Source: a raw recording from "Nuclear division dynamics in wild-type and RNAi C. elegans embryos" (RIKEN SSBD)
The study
A collection of 3D time-lapse DIC recordings of early C. elegans embryos, either wild type or with one gene silenced by RNAi, made to measure nuclear division dynamics.

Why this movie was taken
It is one recording of many, not chosen for what it shows, and may be uneventful. The embryo was treated with RNAi against ddx-23 (F01F1.7), a gene whose name denotes a DEAD-box RNA helicase. The set listed with it has a second ddx-23 RNAi embryo and four wild-type (N2) embryos. Imaging is label-free DIC: there are no fluorescent markers, and contrast comes from optical gradients in the specimen. The six panels are six focal planes of the same embryo, 3.5 µm apart, in reading order (three above, three below), so a nucleus can pass from one panel to the next. Scale is 0.158 µm per pixel. There are 180 frames, 40 s apart, from 0 to 119.3 min; time zero is the start of recording, and time since fertilisation is not recorded. Anterior is not marked. Each frame was shrunk and divided by its median brightness, so overall brightness changes over time cannot be interpreted. 22 frames are missing from this copy and are black; these are gaps, not events. How strongly the gene was silenced is not stated.

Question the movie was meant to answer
When and where do nuclei divide in an early embryo after ddx-23 RNAi, and do their timing, position and movement differ from wild type?

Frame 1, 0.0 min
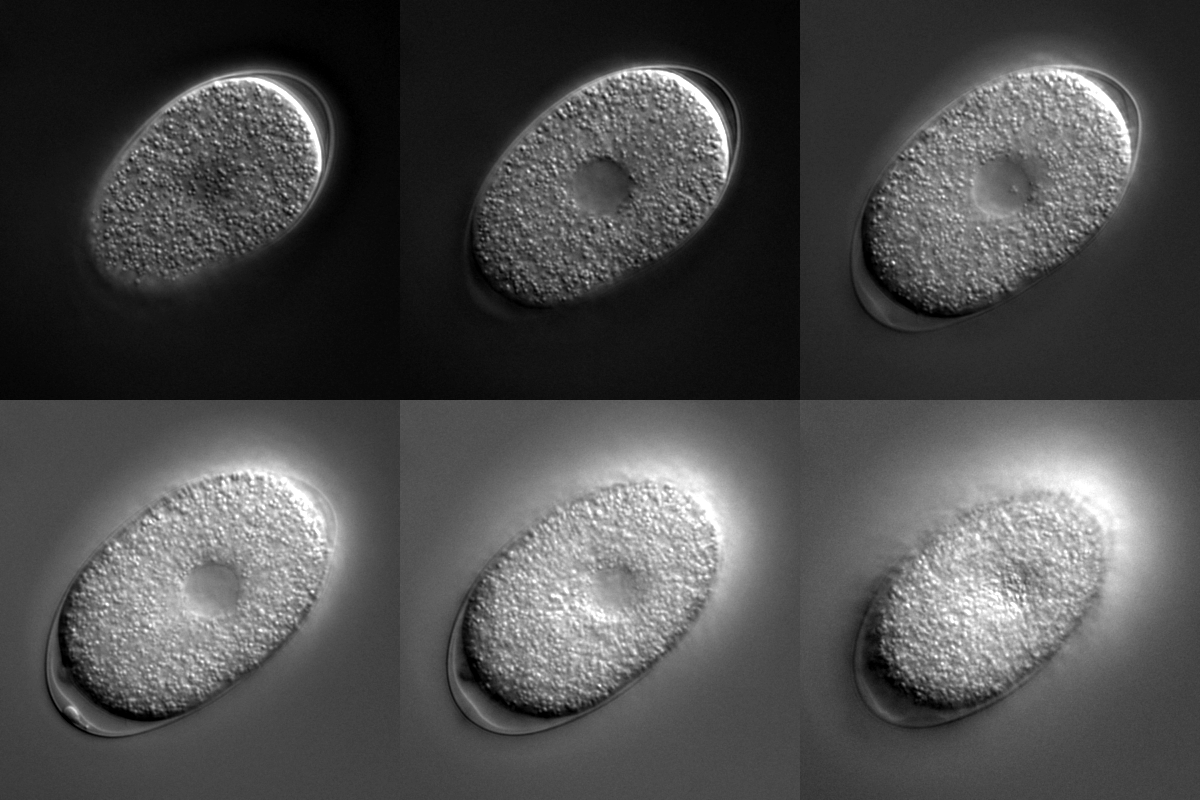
This is a one-cell *C. elegans* embryo inside its eggshell, a large cell packed with yolk granules that give DIC its rough texture. Normally, the egg and sperm pronuclei meet, move to the centre with their centrosomes and rotate, then lose their envelopes as the first spindle forms. PAR polarity and cortical pulling forces shift that spindle posteriorly, producing a larger AB cell and a smaller P1, with AB dividing first. DDX-23 is related to the splicing helicase Prp28, so RNAi probably acts indirectly, by impairing production of proteins the embryo or maternal germline needs. The recording asks whether that changes when and where nuclei divide.

The cell is still undivided, with no furrow, and its nuclear material lies near the middle as a smooth, granule-free region roughly 10 µm across. That clearing spans about four focal planes and shifts slightly between them, which fits closely apposed pronuclei stacked in depth after meeting and centring; a single nucleus cannot be excluded. Its crisp border suggests the envelope is still intact, so the cell is probably in prophase. A small body in the gap at one end may be a polar body, which would hint at the anterior. Nothing here is yet clearly abnormal.

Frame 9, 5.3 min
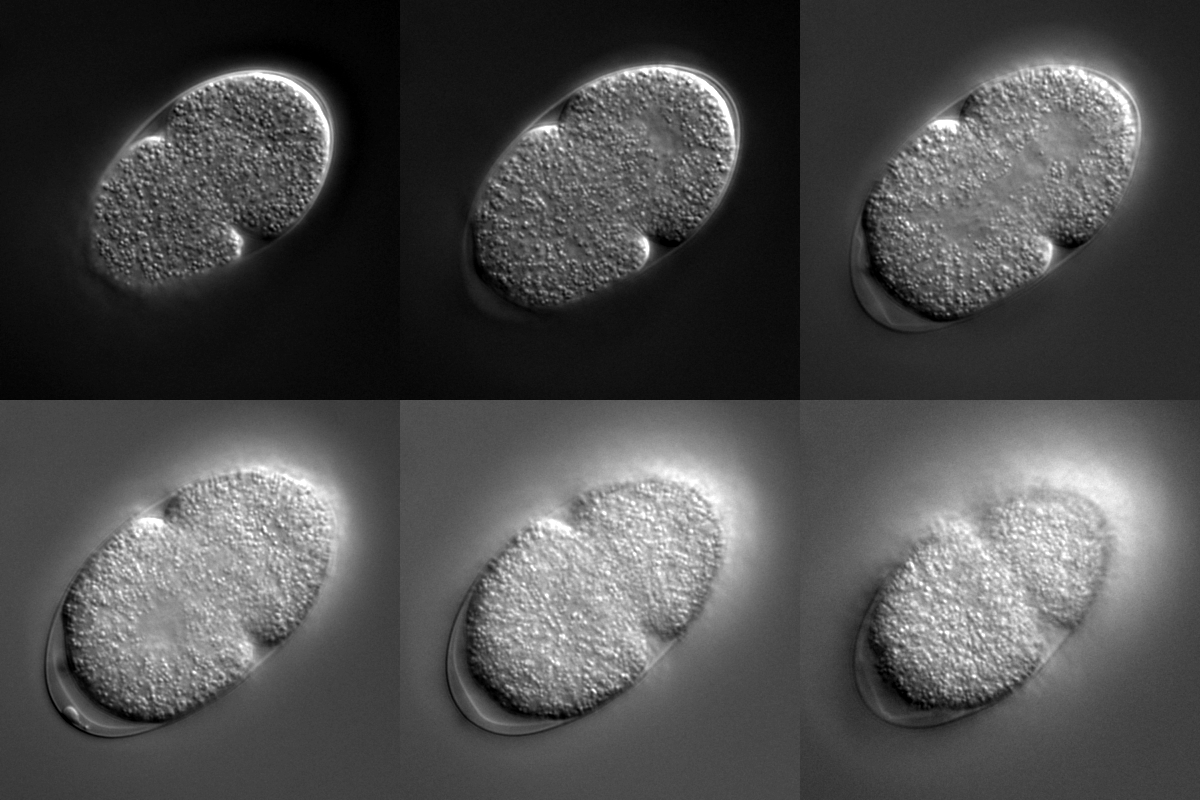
The zygote has passed from prophase into cytokinesis. The sharply bounded nuclear clearing persists at 0.7 min but is small and ragged by 2.0 min, so the envelope broke down in between. By 4.7 min granule-poor zones lie toward both ends, marking the centrosomes and asters of an elongated anaphase spindle, probably drawn apart by cortical dynein. The two poles lie in different focal planes, so the spindle is tilted in depth.

The furrow shows first on one side at 4.7 min and cuts in from both by 5.3 min, as RhoA-driven actomyosin contracts where the spindle signals. It sits off-centre, toward the end away from the presumed polar body, so that smaller half is probably future P1 and the larger one AB; PAR-guided spindle displacement would explain this. The gap at the P1 end closes as the cell is pushed against its shell. About 3–4 min from envelope breakdown to furrowing resembles wild type, with no clear ddx-23 defect yet.

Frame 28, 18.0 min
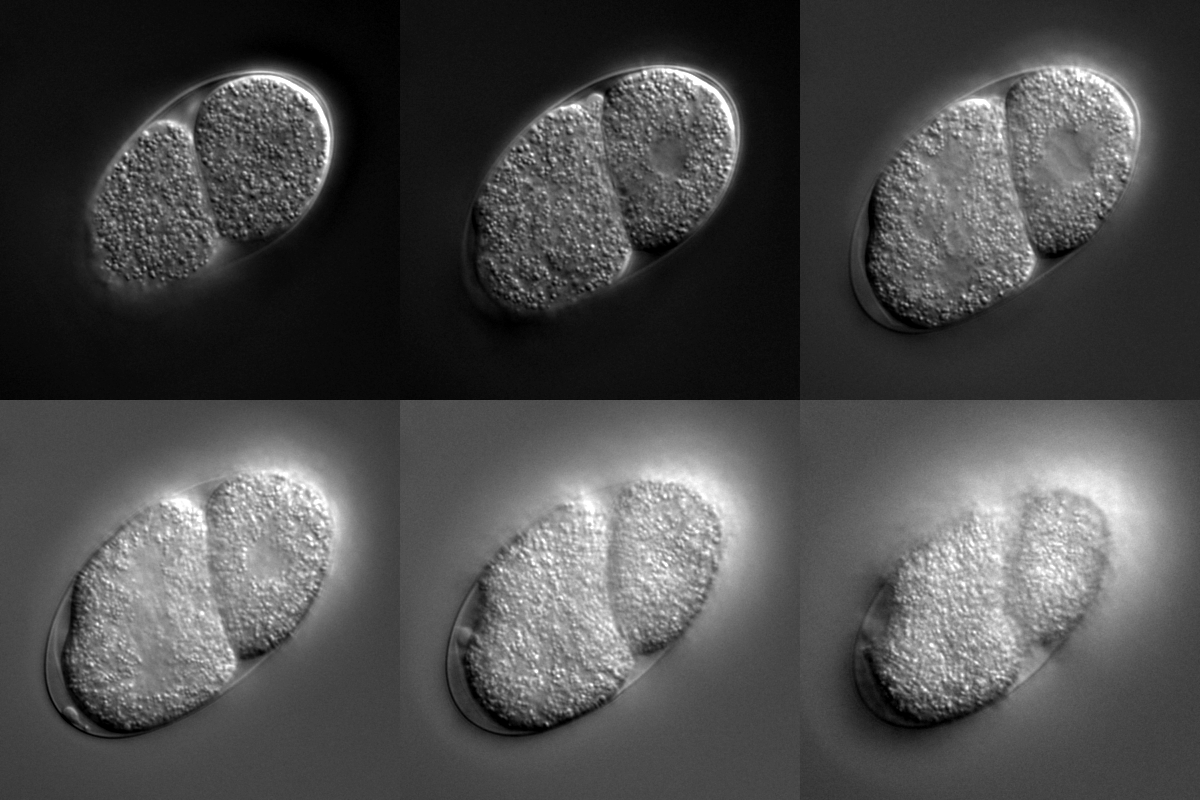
The embryo has completed its first division, and the larger cell, AB, is now in anaphase ahead of P1. At 7.3 min a complete membrane separates the cells and small daughter nuclei have re-formed beside it. Behind the P1 nucleus lies a bar-like granule-free zone, probably the posterior centrosome flattened into a disc by cortical pulling, as in wild type. By 12.0 min both nuclei have grown through nuclear import, with AB's central and P1's toward its posterior.

AB's nuclear outline is ragged by 16.0 min, suggesting envelope breakdown, while P1's is still crisp. By 18.0 min AB has lengthened across the embryo's long axis, with granule-poor spindle poles apart; it bulges against P1 and tilts their boundary. P1's clearing is now more central and less regular, so P1 is probably entering mitosis, though its spindle axis is unresolved. About 14–15 min between successive breakdowns, with AB leading, resembles wild type and strengthens the AB/P1 assignment.

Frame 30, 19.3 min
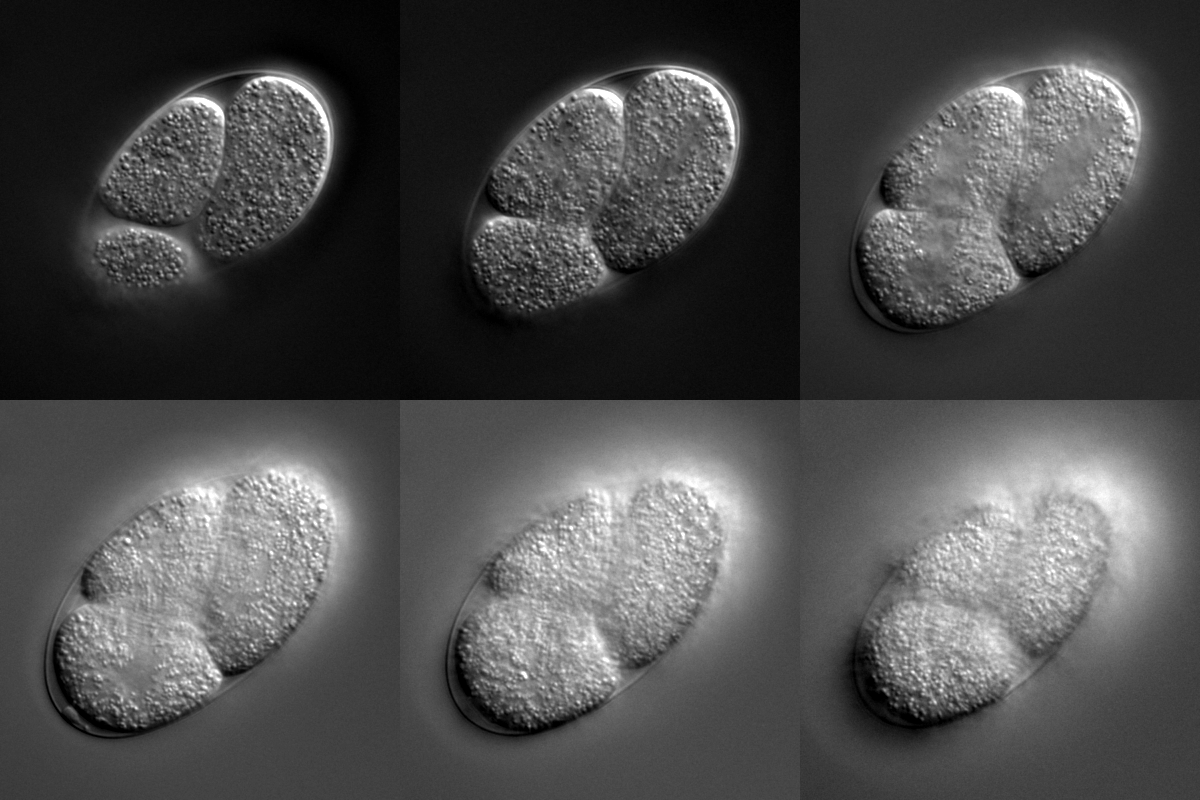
AB is now cleaving into its two daughters. Its furrow bites in mainly from the free surface facing the eggshell, not from the side pressed against P1: at 18.7 min it is a deep one-sided notch, and by 19.3 min a boundary crosses most of the cell in the middle planes, with the daughters fully separate in the uppermost plane. Actomyosin ring closure is often off-centre in *C. elegans* blastomeres; here contact with P1 may also hold back that side. Granule-poor spindle zones persist in both halves, with no distinct daughter nuclei yet.

The division axis is skewing. One daughter slides along P1's flank, probably becoming ABp, while the other keeps the anterior end, probably ABa. P1 is reshaped as well, lengthening as its rounded nuclear clearing gives way to an elongated, oblique granule-poor zone. P1 has probably lost its envelope and is assembling a spindle roughly along the embryo's long axis, a short lag behind AB that resembles wild type.

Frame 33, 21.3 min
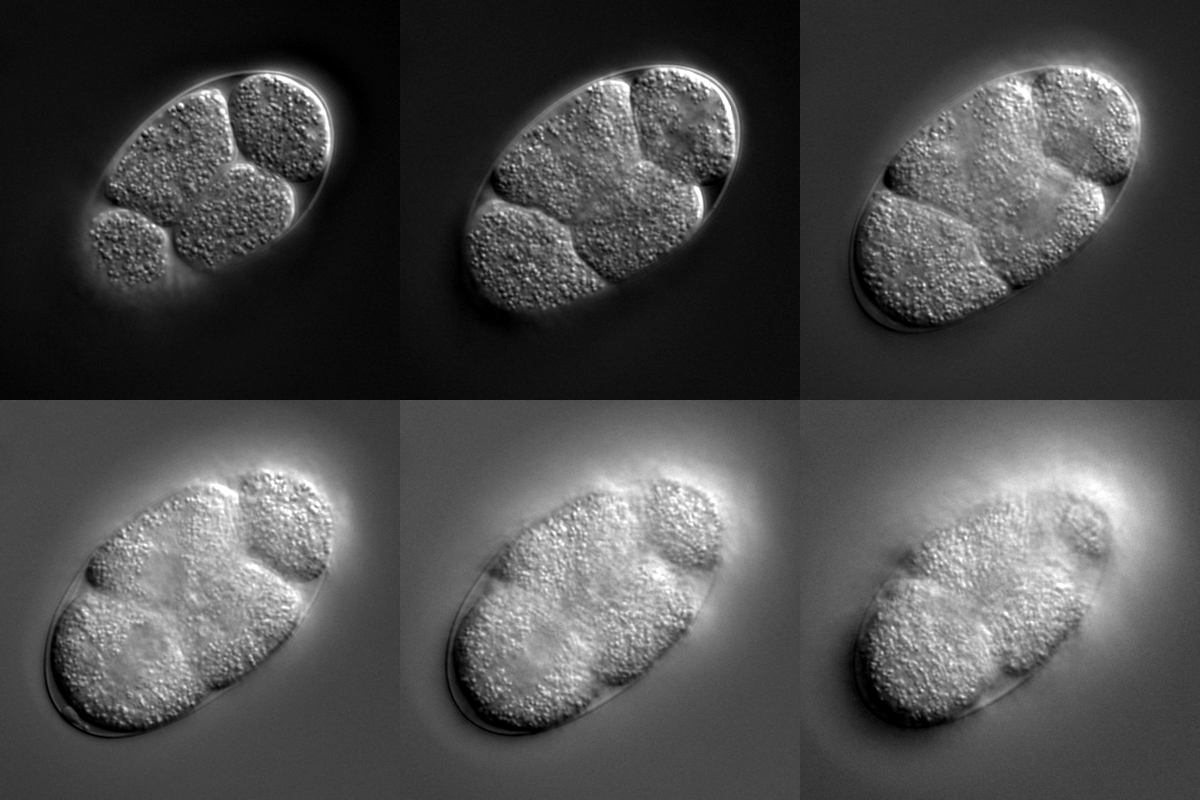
P1 has divided, completing the four-cell stage. It is a single elongated cell without a clear furrow at 20.0 min, but by 21.3 min a membrane separates a smaller posterior daughter, P2, from a larger one, EMS. Furrowing therefore took place largely within about 80 s, and P1 trails AB by roughly 2 min, as expected when PAR polarity delays P1's mitotic entry. The unequal sizes suggest that cortical pulling again displaced the spindle toward the germline side.

The skewed AB division has produced a diamond: ABa stays anterior, ABp lies along one flank, probably dorsal, and EMS lies opposite. P2 touches both ABp and EMS, the contacts through which it sends Notch and Wnt signals in wild type; signalling itself is not visible here. ABa's nucleus is re-forming as a small round clearing, while P2 and EMS still have diffuse granule-poor zones, probably late spindle remnants. Division order and geometry still resemble wild type.

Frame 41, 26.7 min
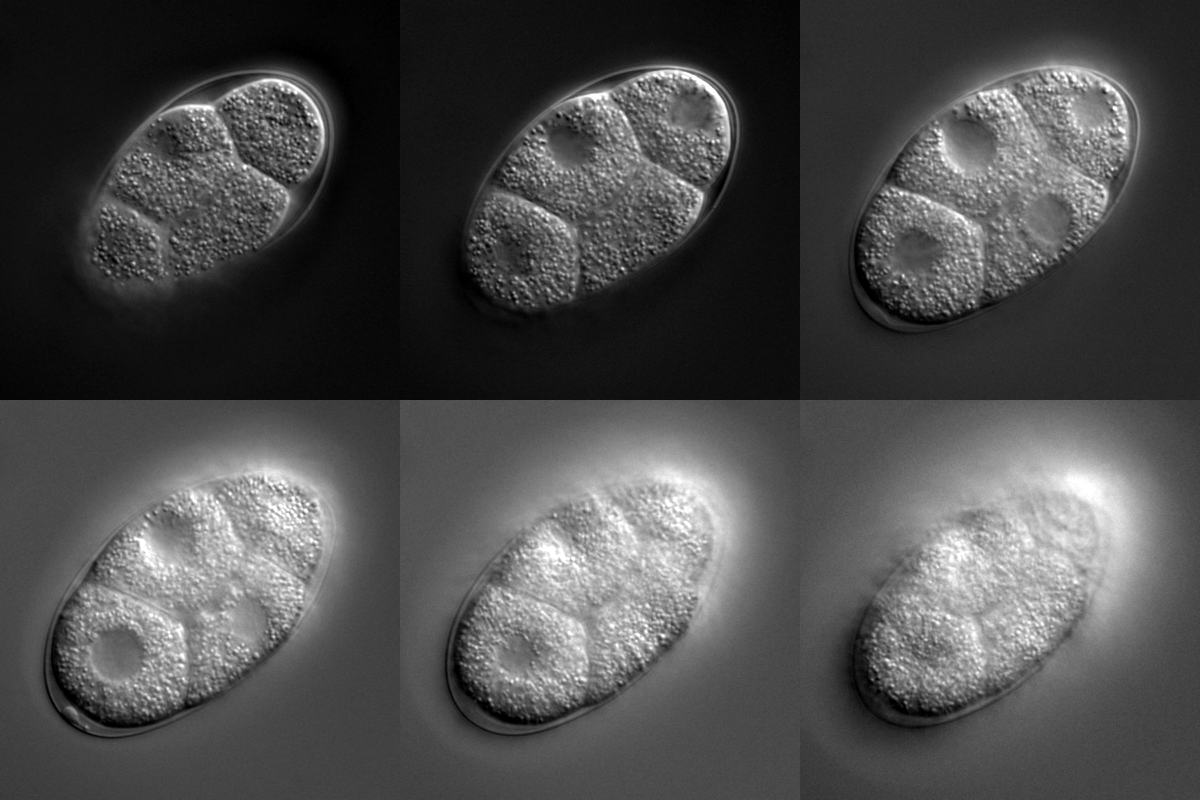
The four-cell embryo is in interphase, rebuilding and enlarging its nuclei after the AB and P1 divisions. ABa's nucleus, already a small disc at 21.3 min, stays ahead. Clear nuclei are evident in ABp, P2 and EMS by about 23.3 min, the two P1 daughters recovering together, as expected for sisters leaving one mitosis. All have crisp edges at 26.7 min, with the AB-derived pair larger than P2's, probably because they started earlier and have more cytoplasm from which to import protein. DNA replication is probably under way but cannot be seen in DIC. No envelope has broken down.

The cells also relax from mitotic rounding. Clefts between neighbours shallow, the gap beside P2 and EMS narrows, and ABa's borders straighten as adhesion spreads the contacts and cortical tension probably falls. ABp's nucleus settles toward its outer side and P2's toward the posterior, while EMS's lies near P2. This diamond and nuclear regrowth still resemble wild type, so no ddx-23 defect is evident.

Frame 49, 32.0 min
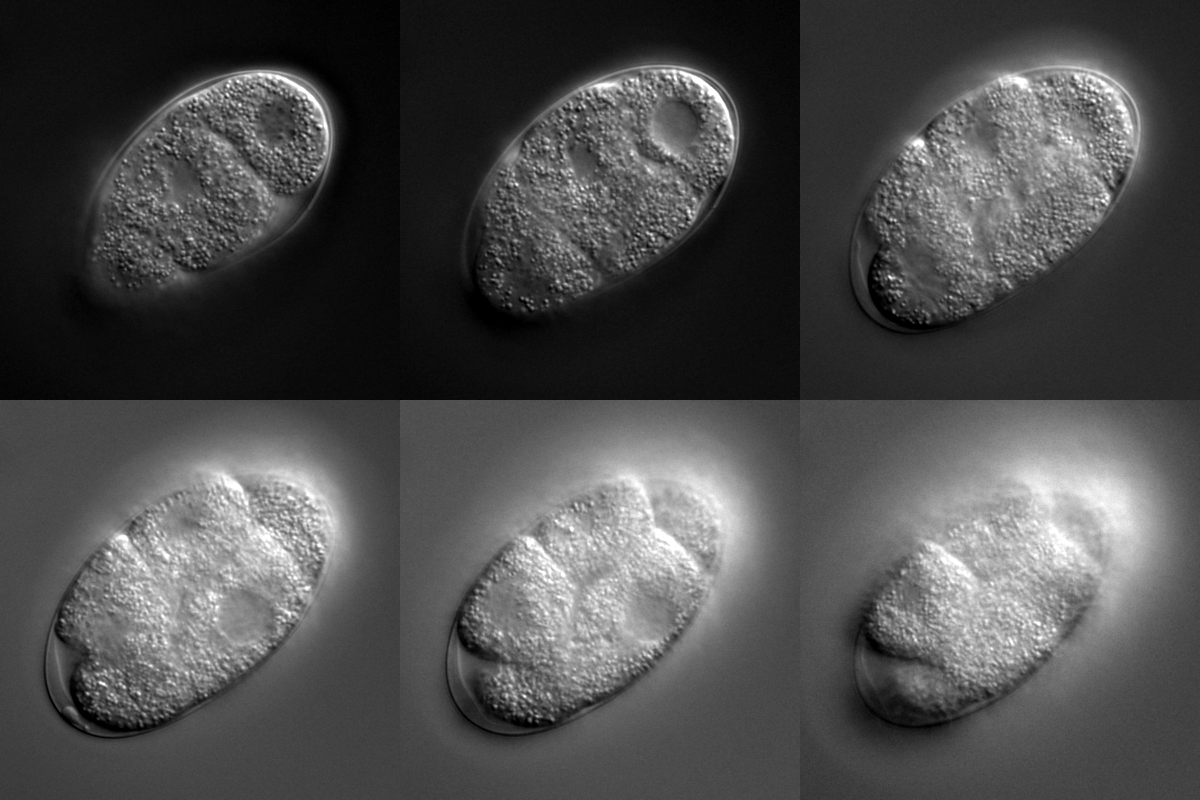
ABa and ABp have entered mitosis together while EMS and P2 stay behind, keeping the AB-lineage lead set up by the earlier asymmetric division. Their nuclei are crisp until 28.7 min and become smaller and less sharply bounded around 30.0 min, so envelope breakdown probably began about then, roughly 14 min after AB's. Cell borders become more curved beforehand, consistent with mitotic rounding.

By 32.0 min ABa is cleaving: a deep notch opens at the anterior end, with granule-poor spindle zones on either side in different focal planes. ABp is probably in anaphase too, with clearings in shallow and deeper planes, but no definite furrow is resolved. Both spindles therefore seem tilted in depth, as expected if these cells divide roughly left–right.

P2 and EMS retain recognisable nuclei, but P2's now lies in shallower planes and EMS's in deeper ones, probably because the elongating AB daughters push them aside. This order resembles wild type.

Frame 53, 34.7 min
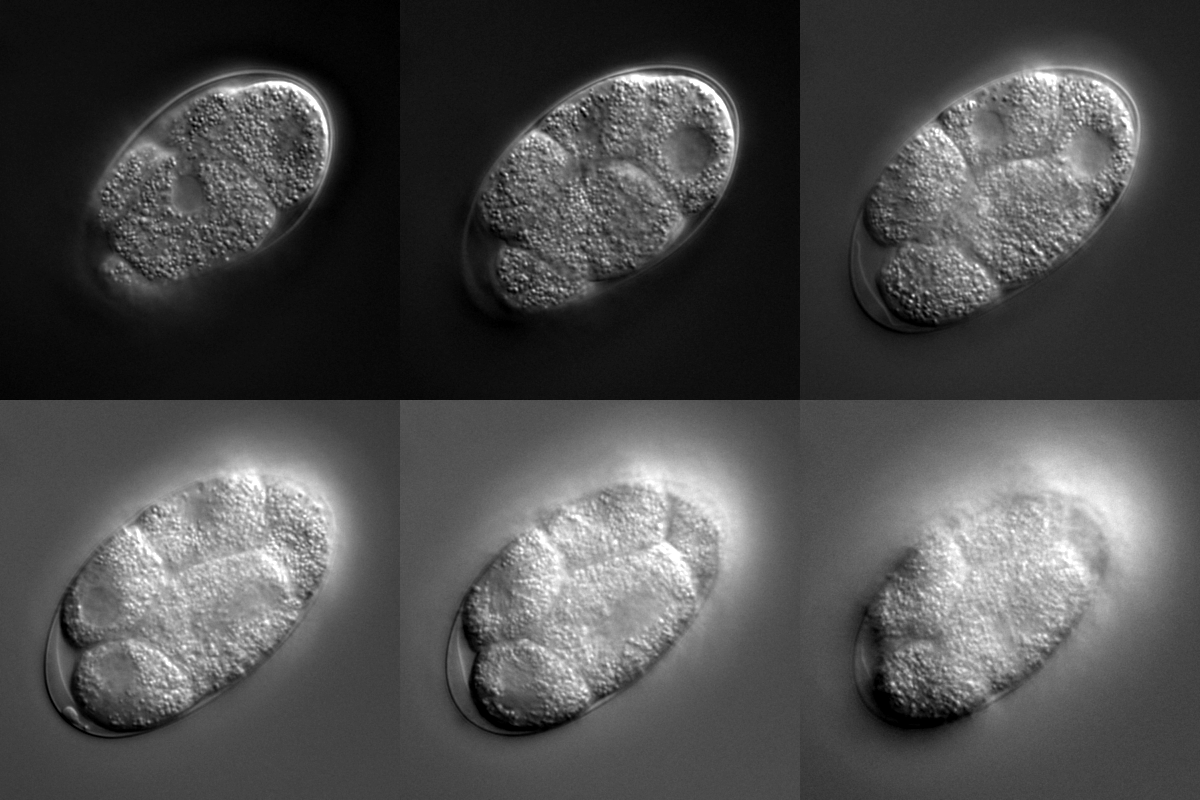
The embryo has reached the six-cell stage. ABa and ABp have each divided into two daughters, while EMS and P2 remain whole. By 33.3 min membranes separate the two ABa daughters at the anterior end, their notch having become a full boundary. ABp's daughters are stacked in depth, one in the shallowest planes and the other in middle and deeper ones, supporting the tilted division suspected earlier.

By 34.7 min the AB daughters have left mitosis and are rebuilding nuclei. The shallow ABp daughter has the clearest disc, its deeper sister a small round clearing, and the ABa daughters weaker ones.

EMS appears to follow next: its border rounds, and its nucleus, still recognisable at 33.3 min, becomes a vague, elongated clearing, so its envelope has probably just broken down. P2's nucleus stays large and crisp, returning to slightly deeper planes, probably as its neighbours relax. An AB, then EMS, then P2 order resembles wild type, with no evident ddx-23 timing defect.

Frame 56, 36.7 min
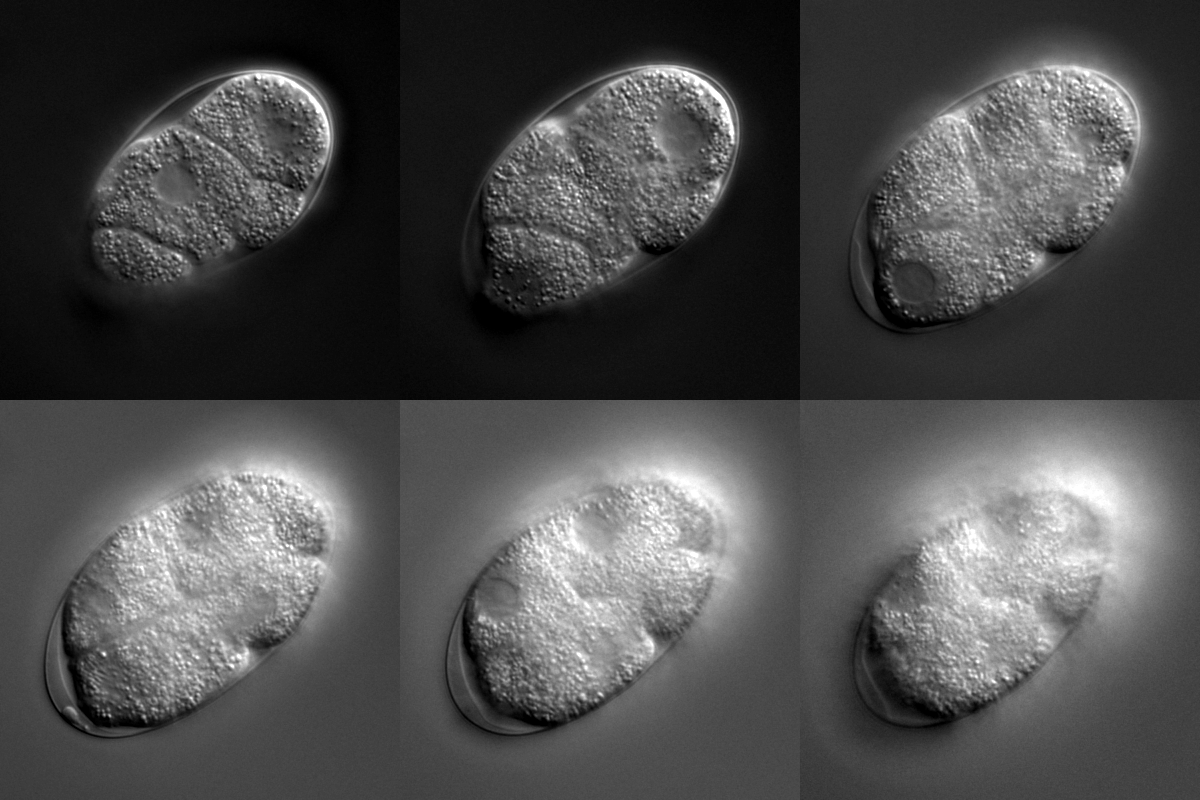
EMS is dividing, taking the embryo toward seven cells while P2 still trails. Its granule-poor spindle region elongates through 35.3 and 36.0 min, and by 36.7 min a notch opens on the presumed ventral surface in several planes. This is most likely the furrow between an anterior MS and a posterior E beside P2. A complete membrane is not resolved. In wild type, Wnt signalling from P2 helps align this spindle.

The AB descendants continue rebuilding nuclei while moving in depth. One ABa daughter's nucleus rises about one plane to become a crisp disc, while its sister's and the deeper ABp daughter's nuclei sit deeper. EMS elongation probably contributes, along with the cortical flows that skew left–right pairs in wild type; handedness cannot be assigned here.

P2's nuclear border is still clear at 36.0 min but blurs at 36.7 min, so envelope breakdown may be starting. The lineage order remains wild-type-like.

